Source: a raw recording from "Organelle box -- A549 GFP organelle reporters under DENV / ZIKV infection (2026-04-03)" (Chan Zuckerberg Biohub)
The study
Live A549 human lung adenocarcinoma cells, each well carrying one GFP-tagged organelle marker, were imaged in 3D every 6 h on a spinning-disk confocal, in two uninfected wells, a Dengue-infected well and a Zika-infected well.

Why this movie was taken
It is one field of the Zika well (D5) for the GOLGA2 marker, from a collection made to follow organelles under infection; it was not chosen for what it shows. For this marker there are 9 Zika, 9 Dengue and 14 uninfected fields. Left panel: GFP-tagged GOLGA2, a Golgi apparatus marker, as a maximum projection that may not span the cells' whole depth, gamma 0.7, fixed contrast, brightest parts may saturate. Right panel: the same field in label-free phase, one plane, reconstructed from brightfield. 0.352 µm per pixel. Only 4 frames, at 0, 6, 12 and 18 h after the first; filming began a few hours after virus was added, exact delay and dose not given. No channel reports which cells are infected. Cells can move, divide or detach unseen between frames. Bleaching, drift and focus are uncorrected. Fields of one well may overlap and are not independent replicates.

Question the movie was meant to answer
Do the GOLGA2 signal and the cells' appearance in phase change over 18 h in a Zika-infected well, and how does this compare with the Dengue and uninfected wells?

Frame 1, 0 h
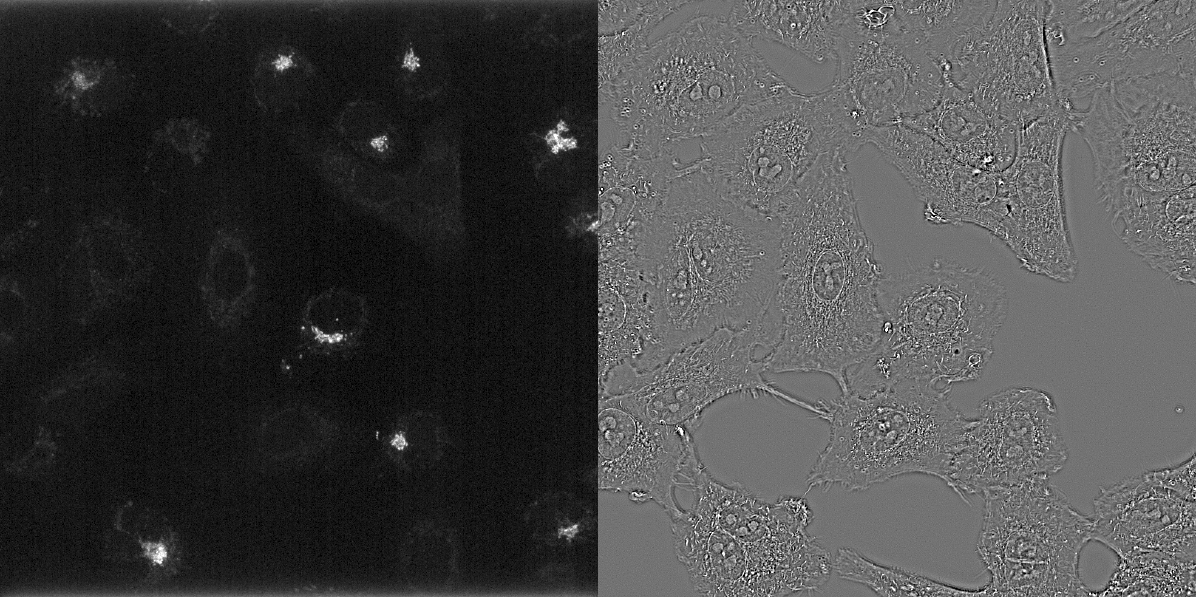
GOLGA2 (GM130) is a matrix protein on the cytoplasmic face of the cis-Golgi, where it helps tether vesicles arriving from the ER and link stacks into a ribbon. In interphase cells, dynein carries Golgi membranes along microtubules toward the centrosome, so the ribbon normally gathers beside the nucleus. Zika virus is known to replicate on remodelled ER membranes and send immature particles through the Golgi, where glycans are processed and furin cleaves prM. The experiment asks whether that traffic, or the cell's response to infection, reshapes the organelle.

At this first time point, most brightly labelled cells hold their Golgi as one compact, lobed cluster. One cell instead drapes it as a crescent along its nucleus, with a few separate puncta nearby, which could be ordinary variation, transport carriers or early dispersal. Many neighbours show only faint perinuclear signal, probably from uneven tag expression, with an ER pool or autofluorescence contributing, so their Golgi shape cannot be judged well.

In phase, the cells are flat, spread and attached, with clear nuclei and nucleoli and open substrate between groups. No widespread rounding or detachment is evident. This hours-old infection may still be silent, and nothing here identifies infected cells.

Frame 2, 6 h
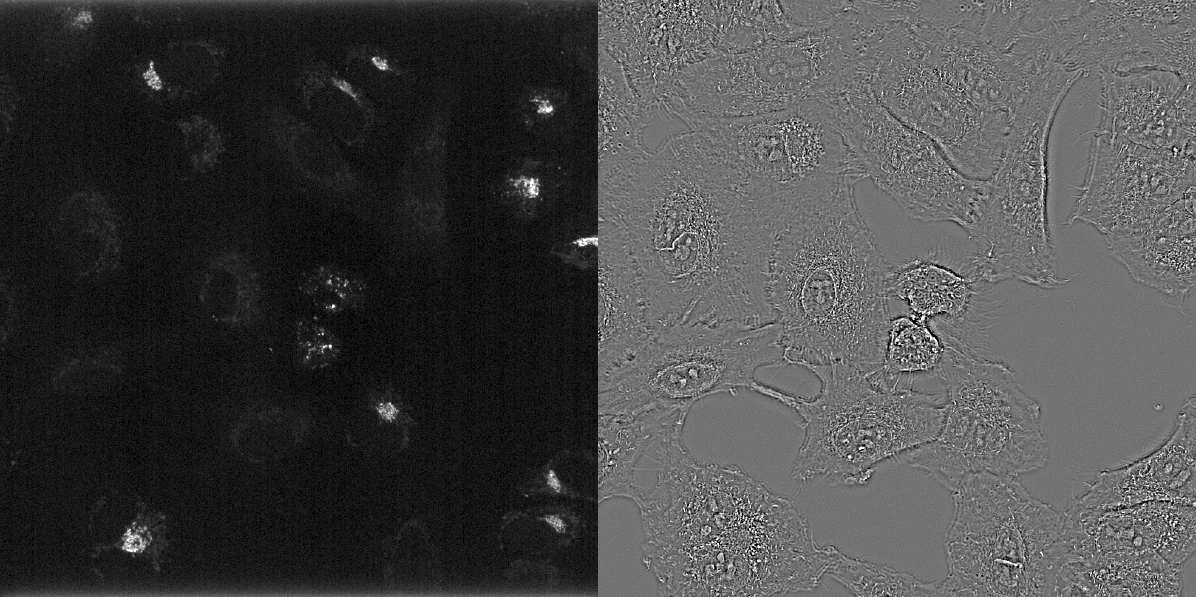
The cell with the crescent-shaped Golgi has most likely divided. In its place sit two small, rounded cells touching each other, ringed by thin fibres that look like retraction fibres left on the substrate. Each carries scattered GOLGA2 puncta instead of a ribbon. In other cells, CDK1 phosphorylates GM130 at mitotic entry, blocking its binding to the tether p115, and the ribbon unlinks and vesiculates. That lets both daughters inherit Golgi membrane, which they rebuild after mitosis. The puncta here fit daughters caught before that rebuilding, although the division itself fell between frames. Infection-driven dispersal with rounding is possible, but the matched pair makes it less likely.

Elsewhere, brightly labelled cells keep a juxtanuclear Golgi. One, probably the same cell as before, now has its cluster stretched along the nucleus, within ordinary remodelling. Most cells remain spread and attached, so neither a field-wide Golgi breakdown nor a cytopathic effect is visible.

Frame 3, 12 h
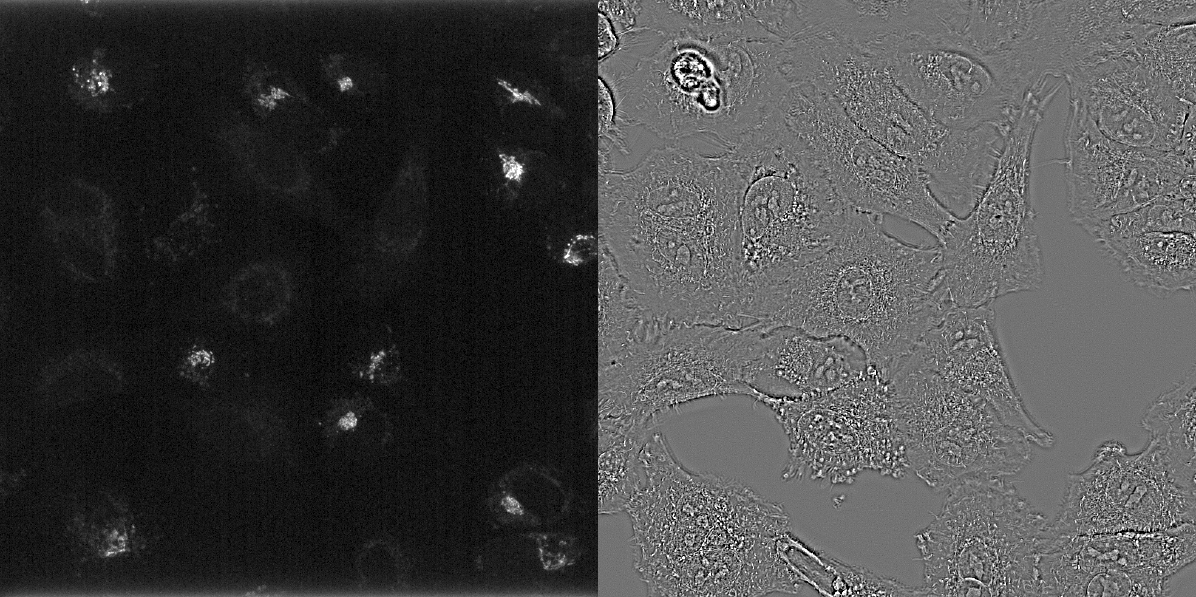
The likely daughter cells have respread and are rebuilding their Golgi. The rounded pair is gone, and near its old site a flat cell holds GOLGA2 in an irregular juxtanuclear cluster with a few outlying pieces. A small cell to its left, with a rounded, grainy cluster, may be its sister, though the 6 h gap prevents tracing. In other cells, phosphatase PP2A dephosphorylates GM130 at telophase and the ribbon reforms (PMC8581157). Such recovery favours division over infection-driven dispersal at 6 h.

Stress is now visible in several cells. One below the small cell has become densely granular with a ragged, bleb-like edge, but it is too weakly labelled to judge its Golgi. Another weakly labelled cell has coarse granules crowded around its nucleus, with faint GOLGA2 scattered among them. A highly refractile, lobed body lies over a flat cell, directly above clumped GOLGA2 puncta. It is probably a dying cell or its remains; the puncta may be its own or the loosened Golgi of the flat cell, which shows no other cluster. Two raised, rounded cells with retraction fibres, cut off by the field edge, could be dividing or detaching. Viral cytopathic effect and ordinary cell death both fit.

Most bright cells keep juxtanuclear Golgi, some looser than before, and in one raised cell it has spread into puncta around the nucleus. No field-wide breakdown is evident.

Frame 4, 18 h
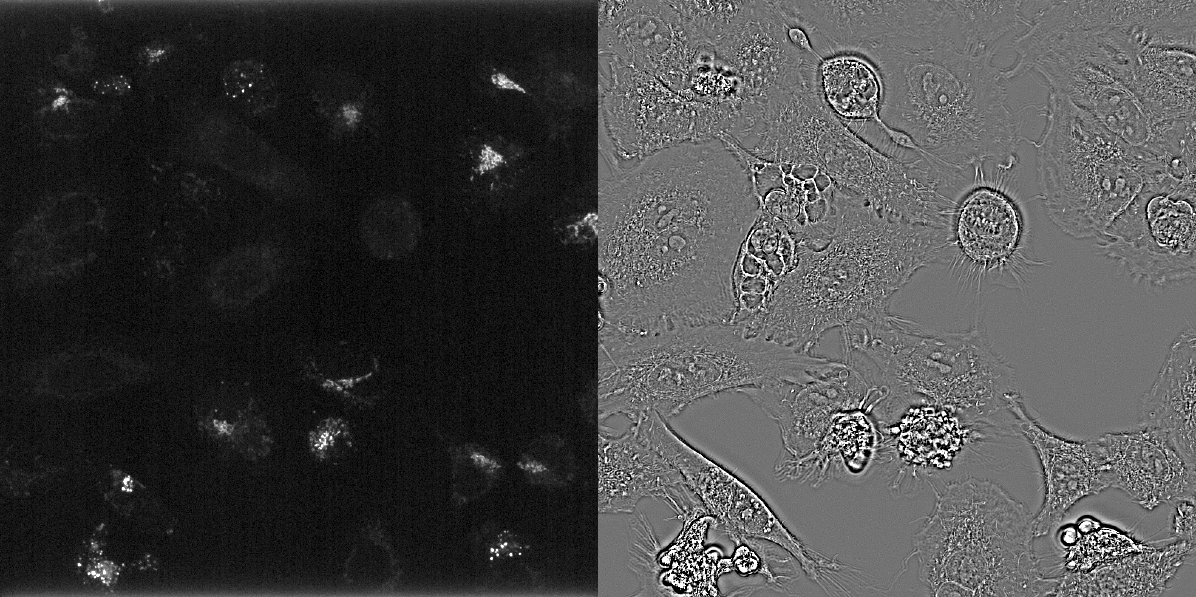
The field has shifted from isolated stress to several dying cells, with Golgi dispersal concentrated among them. At least four cells have shrunk, become coarsely granular or blebbed, and some leave retraction fibres; strongly refractile material now covers about a tenth of the field, against about 3% at 12 h. GOLGA2 lies in scattered puncta or clumps in three of them, including one that probably held a compact cluster at 12 h. The fourth, probably the ragged cell of 12 h, is only faintly labelled. In other dying cells, caspases cleave golgins including GM130 and the Golgi disassembles (PMC4707255), so dispersal here may follow death rather than Zika traffic.

In mid-field, large vacuoles fill one or two cells, where the granular cell with faint scattered GOLGA2 stood before. Zika is known to drive ER-derived vacuolation with paraptosis-like death (PMC6971992), which fits, but no marker identifies these vacuoles or infection.

A smooth, round, weakly labelled cell, ringed by retraction fibres and with a band across its middle like a metaphase plate, is probably in mitosis. A second round cell with dispersed puncta and long beaded processes could be mitotic or retracting; uninfected cells also round up with dispersed GOLGA2 puncta. Flat, attached cells keep juxtanuclear Golgi, one as a crescent, probably in a daughter of the earlier division, so breakdown is cell by cell. Late viral cytopathic effect is plausible, but nothing here shows that the dying cells are the infected ones.

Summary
Dynein and tethering proteins such as GOLGA2 (GM130) normally keep the Golgi as a ribbon beside the nucleus, and the ribbon is dismantled in mitosis or cell death. At 0 h the brightly labelled cells held mostly compact clusters, with one crescent, and all were spread and attached. By 6 h the crescent cell had most likely divided: two small touching cells carried scattered puncta. By 12 h a flat cell near that site had an irregular juxtanuclear cluster, and its possible sister a rounded, grainy one, fitting Golgi reassembly after mitosis. Two granular cells, one with a ragged edge, and a refractile body on a flat cell then marked the first clear stress. By 18 h at least four cells had shrunk, become granular or blebbed; three had GOLGA2 in puncta or clumps and one was too faint to judge. One or two others held large vacuoles. One smooth round cell was probably mitotic, and a second may have been. Flat neighbours kept juxtanuclear Golgi, so dispersal was cell by cell.

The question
Both signals change, and the change is shared with Dengue. In phase, strongly refractile material rose from about 0 to 11% of this field over 18 h, and from 3 to 14% in a second Zika field. In two Dengue fields it rose from 1 to 11% and from 2 to 8%. In two uninfected fields it stayed at or below about 2%, apart from a granular, vesicle-filled patch and three rounded, probably mitotic cells in one field at 18 h. Large vacuoles appeared in both virus wells, so they are not specific to Zika. GOLGA2 changed mainly in shape. Outside strongly refractile cells, its median spread was 2.6 µm in both Zika and uninfected fields at 0 h, then 3.0 against 2.5 µm at 12 h and 2.8 against 2.3 µm at 18 h. Dengue fields loosened similarly. In this field alone it was about 2.6, 2.7, 3.0 and 2.6 µm in only 9 to 11 cells, so mild loosening is not established from it. Total GOLGA2 signal did not fall here (up about 18%), and across the six fields it rose or fell with no pattern by infection. Published work saw fuzzy, dispersed GM130 at 48 h in Zika- and Dengue-infected Vero and BHK-21 cells (PMC8648732). A late effect of infection is therefore well supported but unproven: there are only one Zika and one Dengue well, few fields were compared, infection is unmarked, and the uninfected fields became more crowded, which could itself compact the Golgi.

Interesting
1. Golgi loosening may come before visible death, and full dispersal with it. In the compared virus fields, cells that were not strongly refractile already had looser GOLGA2 at 12 h than uninfected cells, yet one cell here probably kept a compact cluster at 12 h and was dying with puncta at 18 h. Confidence is moderate, limited by cell identity and crowding. Imaging every 10 min with a caspase reporter and viral antigen staining, with and without caspase inhibitor, at matched density, would order the events.

2. Vacuolation may have a precursor. A cell near the later vacuoles already showed scattered, faint GOLGA2 and coarse granules around its nucleus at 12 h. Early ER or endosomal swelling could explain this. Confidence is low to moderate. ER and endolysosomal markers, viral staining and electron microscopy would identify the vacuoles, and Dengue cells would show whether they arise the same way.

3. A neighbour may be clearing a corpse. The refractile body at 12 h is probably the smaller granular body over flat cells at 18 h, with GOLGA2 puncta inside its outline, separate from the neighbours' clusters. Engulfment is possible, but so is simple adhesion; confidence is low. Membrane and lysosome labels in 3D, with blocked phosphatidylserine recognition, would test it.

